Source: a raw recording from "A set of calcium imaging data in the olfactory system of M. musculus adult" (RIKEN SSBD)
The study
In vivo two-photon GCaMP imaging of the adult mouse olfactory system (sensory neuron cell bodies, their axon terminals in glomeruli, and mitral/tufted cell dendrites and cell bodies), comparing activity during nasal airflow and during odors at several dilutions.

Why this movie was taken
It is one of many trials; this one is labelled amyl acetate 1:2000 (inferred from 'aa2000'), and others in the series change nasal airflow. The tissue is olfactory bulb glomeruli, inferred to be mitral/tufted cell dendrites; GCaMP variant not recorded. Artificial sniffing, one cycle per 0.6 s (inferred). Odor times are not recorded; onset at about 43 s is inferred from sampled trials of the series. Both panels show the same 461 x 24 µm strip. Top: gray fluorescence. Bottom: dF/F against the 36-41 s mean, blurred by 4 µm, detector offset not subtracted: black no change, red +30%, yellow +80%, white +150% or more, blue -25%, cyan -50%. Frames are 0.103 s apart, each the mean of 3 scans, from 36.0 to 63.9 s of a 70 s recording. No motion or bleaching correction, so movement can mimic signal changes. The trial was not chosen for its content and may be uneventful.

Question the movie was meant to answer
Does fluorescence in this strip change around the odor period, where and when, and does it vary with the sniff cycle?

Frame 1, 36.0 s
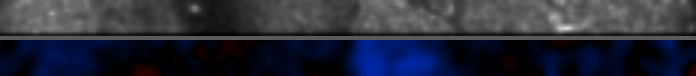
The strip crosses several olfactory bulb glomeruli, where sensory axons sharing one odorant receptor excite the apical dendrites of a matching set of mitral and tufted cells. The GCaMP here is probably in those dendrites, so fluorescence reports calcium entering through glutamate receptors and voltage-gated channels as they depolarise, smoothed by the indicator's kinetics. Periglomerular and short-axon cells, presumably unlabelled, shape this drive by inhibition. Each artificial sniff delivers air to the nose, and sensory neurons can respond to airflow itself as well as odor, so some glomeruli may pulse every 0.6 s before any odor comes. The trial asks what amyl acetate, expected near 43 s, adds to that rhythm.

At this pre-odor moment most neuropil lies close to its own average. One glomerulus, a grainy patch beside a thin dark boundary, is the clearest exception: it sits roughly 15% below its 36-41 s mean, and the drop largely fills that patch and fades outside it. The glomerulus at the far end is also about 5% low. The grainy glomerulus's dendrites are therefore probably in a low-calcium phase of an ongoing fluctuation, either a trough between sniffs or something slower. Tissue movement is less likely to respect a glomerular outline, but one frame cannot exclude it or establish a rhythm. The dim gap elsewhere is probably interglomerular tissue or a vessel's shadow.

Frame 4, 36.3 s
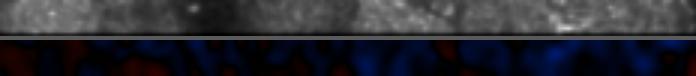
The dendrites of the low glomerulus are refilling with calcium: over 0.3 s, half of one artificial sniff, its fluorescence climbs from about 15% below its mean to only slightly below it. The rise is stepwise across successive frames and is shared across the patch, as expected if one receptor-matched set of sensory axons drives its mitral and tufted cells together. Air entering the nose may supply that drive, since no odor is expected yet, although a slower spontaneous fluctuation would look the same until the rise repeats every 0.6 s.

The brighter glomerulus at the far end, with a small bright spot inside, also gains calcium, from about 5% below its mean to 2% above. That is small, but it fills the glomerulus, while the dim neuropil next to it changes by only 1-2%, so these dendrites are probably fluctuating too. The rest of the neuropil shows no coordinated change. Bright spots and dark boundaries hold their positions, which weakens sideways tissue movement as the cause; small focus shifts remain possible.

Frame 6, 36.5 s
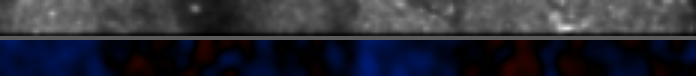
Calcium now falls together in two glomeruli separated by neuropil that stays near its mean, probably because sniff-driven excitation is fading in both. The end glomerulus drops over 0.2 s from about its mean to roughly 6% below, and the fall stops near its border, so with its earlier small rise it is tracing out a glomerulus-wide fluctuation.

The grainy glomerulus dips again about 0.5 s after its first low, to about 7% below its mean, less deeply than before. That spacing fits a 0.6 s sniff cycle, but one repeat cannot establish the rhythm, and the shallower second low could mean that a slower rise underlies it. As excitation wanes, pumps and exchangers would clear dendritic calcium, and periglomerular inhibition may help; neither is visible here.

Bright spots hold their positions, arguing against a large sideways shift, though a small focus change could still contribute. Small positive patches elsewhere remain within flicker.

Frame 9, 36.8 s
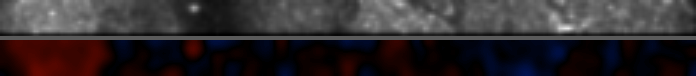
The dendrites of the end glomerulus refill with calcium and overshoot, probably because the next sniff has brought a new volley of sensory input. Their signal climbs from about 6% below the mean to roughly 9% above it in 0.3 s, passing the mean about 0.1 s in and still rising in the latest frame. The rise fills the glomerulus and stops at its edge, as expected for dendrites sharing one set of receptor-matched axons. Coming about 0.6 s after its earlier small rise, it fits the sniff cycle, though a few more repeats are needed.

The grainy glomerulus recovers too, but later and less: it stays low for another 0.1 s, then returns to about its mean. Different receptor sensitivity to airflow or different local inhibition could explain the lag, if it persists. Neuropil between them only flickers, which argues against a strip-wide focus shift; a small positive spot over the bright point in the dark gap could be slight movement.

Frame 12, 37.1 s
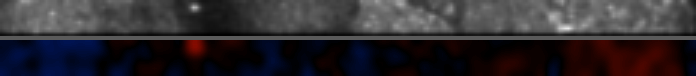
Two glomerular territories now move in opposite directions, and they appear to follow different clocks. The end glomerulus loses dendritic calcium steadily, from about 9% above its mean to roughly 6% below in 0.3 s, as excitation presumably wanes and calcium is extruded. This low comes about 0.6 s after its last one, the best match yet to the sniff cycle.

At the opposite end, dendrites beyond the bright curved process gain calcium over the same frames, reaching about 6% above their mean. They have been climbing slowly since about 36.5 s, through one whole cycle of the end glomerulus and without a dip of their own, so this looks like slow ongoing activity, not a delayed sniff volley; weak coupling to airflow, or drive that is steady across the sniff, could explain that. The glomerulus beside the diagonal dark boundary only flickers.

Opposite changes rule out a uniform focus shift, though tissue tilt remains possible. The bright point in the dark gap dims and recovers within 0.1-0.3 s; its drop looks too fast for GCaMP decay and suggests slight movement.

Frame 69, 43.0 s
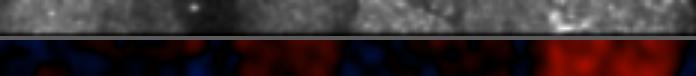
The dendrites of the glomerulus beyond the bright curved process have just taken up calcium together, possibly the start of the amyl acetate response. This glomerulus had drifted slowly, reaching at most about 10% above its mean near 41.1 s, and was back at its mean; it now steps to roughly 15% above within one frame, 0.1 s. The rise fills the territory and stops at both borders, suggesting that one receptor's axons have begun exciting their mitral and tufted cells. The timing matches the inferred onset near 43 s, but the step only slightly exceeds its earlier waves, and a single frame cannot show whether it grows, lasts or follows the sniffs.

Since 37.1 s the end glomerulus has pulsed without a gap, peaking 4-9% above its mean every 0.6 s through 42.8 s, with lows 5-7% below for most of that time. So regular a rhythm at the sniff period makes airflow-linked sensory drive very likely. The grainy glomerulus adds a weaker 0.6 s ripple to slower waves, with lows near 41.4, 42.0 and 42.6 s. Neither is clearly recruited now. The dim neuropil beside the dark gap is about 5% up, as it often was in the last two seconds, so an odor effect there is uncertain. Stable landmarks make movement an unlikely cause of the new rise.

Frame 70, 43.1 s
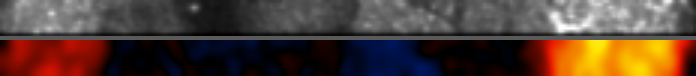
The dendrites of the strongly driven glomerulus keep loading calcium, so the sensory volley is still building or GCaMP is still catching up with it. In 0.1 s their signal climbs from about 15% to roughly 60-70% above the mean, far beyond any airflow fluctuation here. The rise still fades at the glomerular edges and brightens the fine processes inside, fitting shared receptor input to many dendrites and making an amyl acetate response more likely.

The end glomerulus, which did not look recruited a frame ago, now jumps from near its mean to about 20% above, twice its earlier peaks. Its next sniff-linked rise was due about now, so this volley arrives on schedule but much enlarged. Its axons probably respond about 0.1 s later than the strong glomerulus's, but an unusually large airflow pulse is possible.

The grainy glomerulus falls to around 5-7% below its mean. Lateral inhibition could do this, but its sniff troughs were as deep. The dim neuropil beside the gap returns to its mean, so its rise was probably not an odor response.

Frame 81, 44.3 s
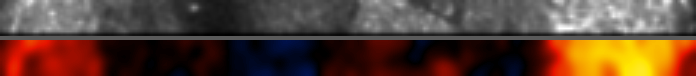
Amyl acetate has probably driven three glomeruli through one large, shared transient that is now subsiding. Dendritic calcium in the strongest glomerulus peaks near 135% above its mean around 43.5 s, stays high for about 0.4 s, then falls to roughly 70%. The end glomerulus reaches about 110% but drops sooner, to near 20-25%, so its receptor drive was probably weaker or more quickly curtailed by inhibition.

The grainy glomerulus swings from about 5% below to nearly 30% above its mean by 43.5 s, stopping at its diagonal border, then returns close to baseline. Its earlier dip therefore looks more like a sniff trough than sustained lateral inhibition. Its later start suggests less sensitive receptors.

The dim neuropil between the dark gap and the grainy glomerulus does not join in and dips to about 5% low from 43.6 s; surround inhibition is possible but unproven. The neuropil next to the end glomerulus gains about 10%, perhaps partly light spread from its bright neighbour. Two sniffs should fit in this interval. The grainy glomerulus does show a small second rise about 0.5 s after its peak, at 44.0 s, but the two strongest show none: slow GCaMP decay may merge their volleys, or receptor adaptation and presynaptic inhibition may weaken the second.

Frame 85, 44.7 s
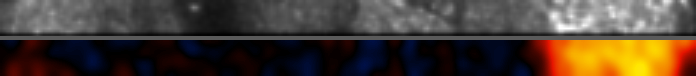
Receptor drive now persists mainly in one glomerulus. Dendrites of the strongest responder not only hold their calcium but briefly regain some, from about 70% above the mean to 85% by 44.5-44.6 s, before slipping back to roughly 70%. This shallow rise spans the territory and lasts several frames, so renewed calcium entry is likely, perhaps from another sniff's volley, though one bump cannot prove locking to the sniff.

The end glomerulus meanwhile falls from about 20-25% to nearly its mean in 0.4 s, most of it in the first 0.2 s, with elongated processes at its outer side emptying last. Before odor it peaked every 0.6 s, yet since its large load it has passed two due times, near 44.0 and 44.6 s, without a rise; adapted receptors, feed-forward inhibition or depressed transmitter release could have silenced those volleys. Such quick clearance makes slow GCaMP decay alone, which I offered earlier, a poor explanation for the strong glomerulus's plateau. The strong glomerulus's receptors probably have higher amyl acetate sensitivity, or its output is less inhibited.

The grainy glomerulus stays near its mean. The dim neuropil's dip fades into flicker while the strong glomerulus remains active, weakening the idea of sustained surround inhibition from it.

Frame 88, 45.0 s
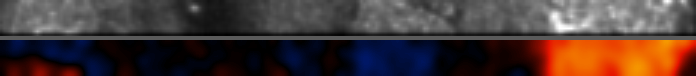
Amyl acetate now seems to excite the strongest glomerulus in pulses riding on a declining calcium load. Its dendrites clear calcium quickly, from about 70% above the mean to roughly 40% by 44.9 s, then regain nearly 10% in the latest frame, across the whole territory. This low comes about 0.6 s after the one near 44.3 s, matching one artificial sniff, so the earlier bump was more likely a sniff volley. The lower trough suggests that excitation between volleys is waning, through receptor adaptation, inhibition or odor clearance.

The end glomerulus slips to around 5% below its mean at 44.9 s and recovers to it with the strong one, as if sharing that sniff. This low is no deeper than its pre-odor troughs and falls where its old rhythm predicts one. Its lower margin stays positive where bright processes lie, so slight movement may contribute there.

The grainy glomerulus reaches its low, about 6-8% below, just as the others turn upward, and the dip fills its patch. Its depth matches pre-odor troughs, so airflow rhythm explains it without invoking odor-driven inhibition; the lag is only about one frame, too short to establish a different phase.

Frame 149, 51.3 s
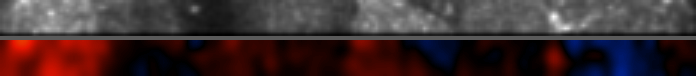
Sniff-locked excitation has returned to the end glomerulus and outlasts that in the strongest responder. From 45.2 s the end glomerulus fires an unbroken train of pulses 0.6 s apart, in step with its pre-odor rhythm: peaks grow from about 28% to 46% above its mean by 46.4 s, then ease to about 24%, with lows sinking from about 15% to its mean. These are several times its pre-odor pulses, so amyl acetate is probably still arriving with each sniff, and the two missed volleys before 45 s look like a brief loss of drive after the first strong load. The slow decline in peak height fits receptor adaptation or growing inhibition.

The formerly strongest glomerulus pulses at the same times, from peaks near 70% at 45.1 s to 27% at 47.6 s, and crosses below its mean near 49 s. It now swings between its mean and 10% below. Adaptation of its receptor neurons, lasting inhibition or a calcium-dependent afterhyperpolarisation could explain this undershoot, which develops while the end glomerulus is still strongly driven. A positive strip beside the bright curved process suggests that slight displacement contributes locally.

The dim neuropil beside the dark gap also follows the sniff weakly, with peaks about 0.2 s after the end glomerulus's, as if its input or disinhibition arrives later in each cycle. The grainy glomerulus keeps only weak modulation, in step with the end glomerulus.

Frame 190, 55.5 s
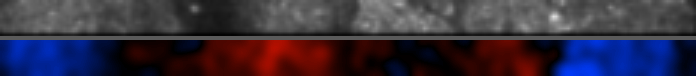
The sniff-linked drive to the end glomerulus stops, and its dendrites empty of calcium, probably because the odor has ended. Until then it was still pulsing as at 51.3 s: a low near 54.6 s, then a peak about 23% above its mean at 54.8 s. The next rise, due near 55.4 s, does not come. Calcium instead falls continuously to about 15% below the mean, deeper than its earlier troughs, so even the ordinary airflow response is missing. The former strongest responder, which kept pulsing while sinking, misses its upturn too and lies about 16% below its mean.

Neuropil beside the dark gap instead gains calcium within half a second, from about 5% to 15% above its mean, as in an off response or release from lateral inhibition; other work finds juxtaglomerular cells that fire when an odor ends [PMC3578271]. The grainy glomerulus still makes a small rise at 55.4 s, when the end glomerulus's is missing, so the sniffs have probably not stopped.

The lapse comes about 12 s after the response began. When airflow alone was raised in this same strip, the end glomerulus's extra drive also ended after about 12 s, leaving it below its mean, which favours the end of a stimulus over a chance missed sniff. The bright curved process fades in the same frames, leaving a slight focus change possible.

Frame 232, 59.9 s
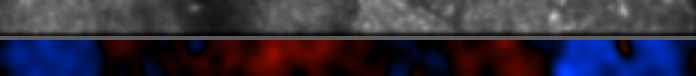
The end glomerulus has stayed uncoupled from the sniff for about three seconds and is only now starting to follow it again. From 55.6 to 58.2 s its dendrites lie 13-16% below their mean with almost no pulsing. Shallow rises then appear at 59.0 and 59.6 s, to 8% and 6% below, one sniff apart and larger than the flicker just before, so sensory drive is probably returning.

The airflow itself has not stopped: the grainy glomerulus keeps its weak 0.6 s rhythm throughout, including peaks at 58.4, 59.1 and 59.7 s, the middle one about 10% above its mean. The end glomerulus's silence must therefore be its own, through adapted receptor neurons, depressed release from their terminals or lasting inhibition. In other work, suppressed calcium in mitral and tufted dendrites nearly always went with reduced glutamate input [PMC8059884], which favours the sensory side.

The former strongest responder stays about 15-18% below its mean with no detectable pulsing. The bright curved process is clear again while this territory remains low, which weakens the focus change I raised earlier as the main cause. A bright point inside it, present since about 57.0 s, could be a structure brought in by slight movement or one process that has become active.

Neuropil beside the dark gap peaked 15-19% above its mean by 56.1 s and has sagged to about 10%, with small sniff-linked ripples, as a fading off response would.

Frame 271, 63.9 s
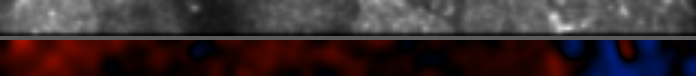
Sniff-linked excitation has returned fully to the end glomerulus. Its pulses have grown back over four seconds, and its dendrites now swing between their mean and about 10% above, with peaks at 63.2-63.3 and 63.8-63.9 s, one artificial sniff apart. These pulses match the pre-odor size, not the larger ones at 51.3 s, and keep their old timing. Since the grainy glomerulus never lost its rhythm, recovery of this glomerulus from adaptation or inhibition explains the return better than resumed airflow.

The former strongest responder shows weak upturns at the same times and is climbing slowly, but is still about 5-10% low in much of its territory. The sharp positive edge beside the bright curved process suggests slight displacement contributes to that deficit.

Neuropil beside the dark gap remains about 5-10% up, its off response largely faded, and its peaks near 62.9 and 63.5 s follow those of the end glomerulus by about 0.2 s, the same lag as during the odor. That is a third of a cycle, so delayed input fits better than strict alternation. The grainy glomerulus still pulses weakly, lowest near 62.8-63.0 s.

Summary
Sensory axons carrying one receptor converge on each glomerulus and excite a matching set of mitral and tufted cells, whose dendritic calcium GCaMP probably reports here. Before odor, the end glomerulus pulsed regularly every 0.6 s, 5-9% about its mean, and the grainy one more weakly; the glomerulus that later responded most drifted slowly with no sniff rhythm. From 43.0 s that glomerulus loaded calcium, peaking near 135% above its mean at 43.5 s. The end glomerulus followed 0.1 s later, reaching about 110%, and the grainy one gained nearly 30%. The end glomerulus then emptied and skipped two sniffs, but from 45.2 to 54.8 s it pulsed with every sniff, peaks declining from about 46% to about 20%. The strongest pulsed in step, fell below its mean near 49 s and kept sinking. At about 55.2 s both stopped pulsing and dropped to 15-18% below their means, while neuropil beside the dark gap rose 15-19%. This is probably the end of the odor. The end glomerulus regained its pre-odor pulses between 59 and 63 s; the strongest recovered slowly.

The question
Yes, for where and when. Fluorescence rises steeply at 43.0-43.5 s in two glomeruli and less in the grainy one, within their borders, and a second switch comes at about 55.2 s, 12 s later. The valve times are not recorded. In a trial with increased airflow in the same strip, the end and grainy glomeruli also rose (about 57% and 20%) and the end one stayed driven for about 12 s, but the strongest did not rise and sank nearly 20%. Amyl acetate is therefore the best explanation for the strongest glomerulus, while the other two may combine odor and airflow effects. Variation with the sniff is clear: the end glomerulus follows a 0.60 s period before odor, from 45 to 55 s and again by 63 s with unchanged timing; the strongest does so only from about 44.5 to 55 s; the dim neuropil beside the gap lags the end glomerulus by about 0.2 s. Without an airflow trace, sniff phase cannot be assigned.

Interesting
1. The strongest glomerulus falls below its pre-odor mean from about 49 s and is still low at 63.9 s. It sank similarly during increased airflow with no preceding calcium load, so the undershoot need not be an after-effect of strong firing. Reduced glutamate input is plausible, since suppression in these dendrites usually accompanies it [PMC8059884]; inhibition and slight displacement remain possible. Confidence is moderate for the drop, low for its cause. Glutamate imaging with a calcium-insensitive marker would test this.

2. At about 55.2 s two glomeruli lose their pulses while neuropil beside the dark gap gains calcium. The grainy glomerulus keeps its 0.6 s rhythm, so the airflow probably did not pause; odor offset, post-stimulus depression and an off response fit better. After increased airflow ended, the end glomerulus was also depressed, but a different neighbour rose. I am fairly confident of the event, less so of its cause. Recorded valve times, varied odor durations and GABA blockers would separate these.

3. The end glomerulus fires one large transient, skips two sniffs, then responds to every sniff for 10 s at several times its pre-odor size. A brief depression of sensory terminals or a burst of feed-forward inhibition could cause the gap. Confidence is high for the pattern, low for the mechanism. Repeated trials imaging the axon terminals would show whether the gap is already present in the input.

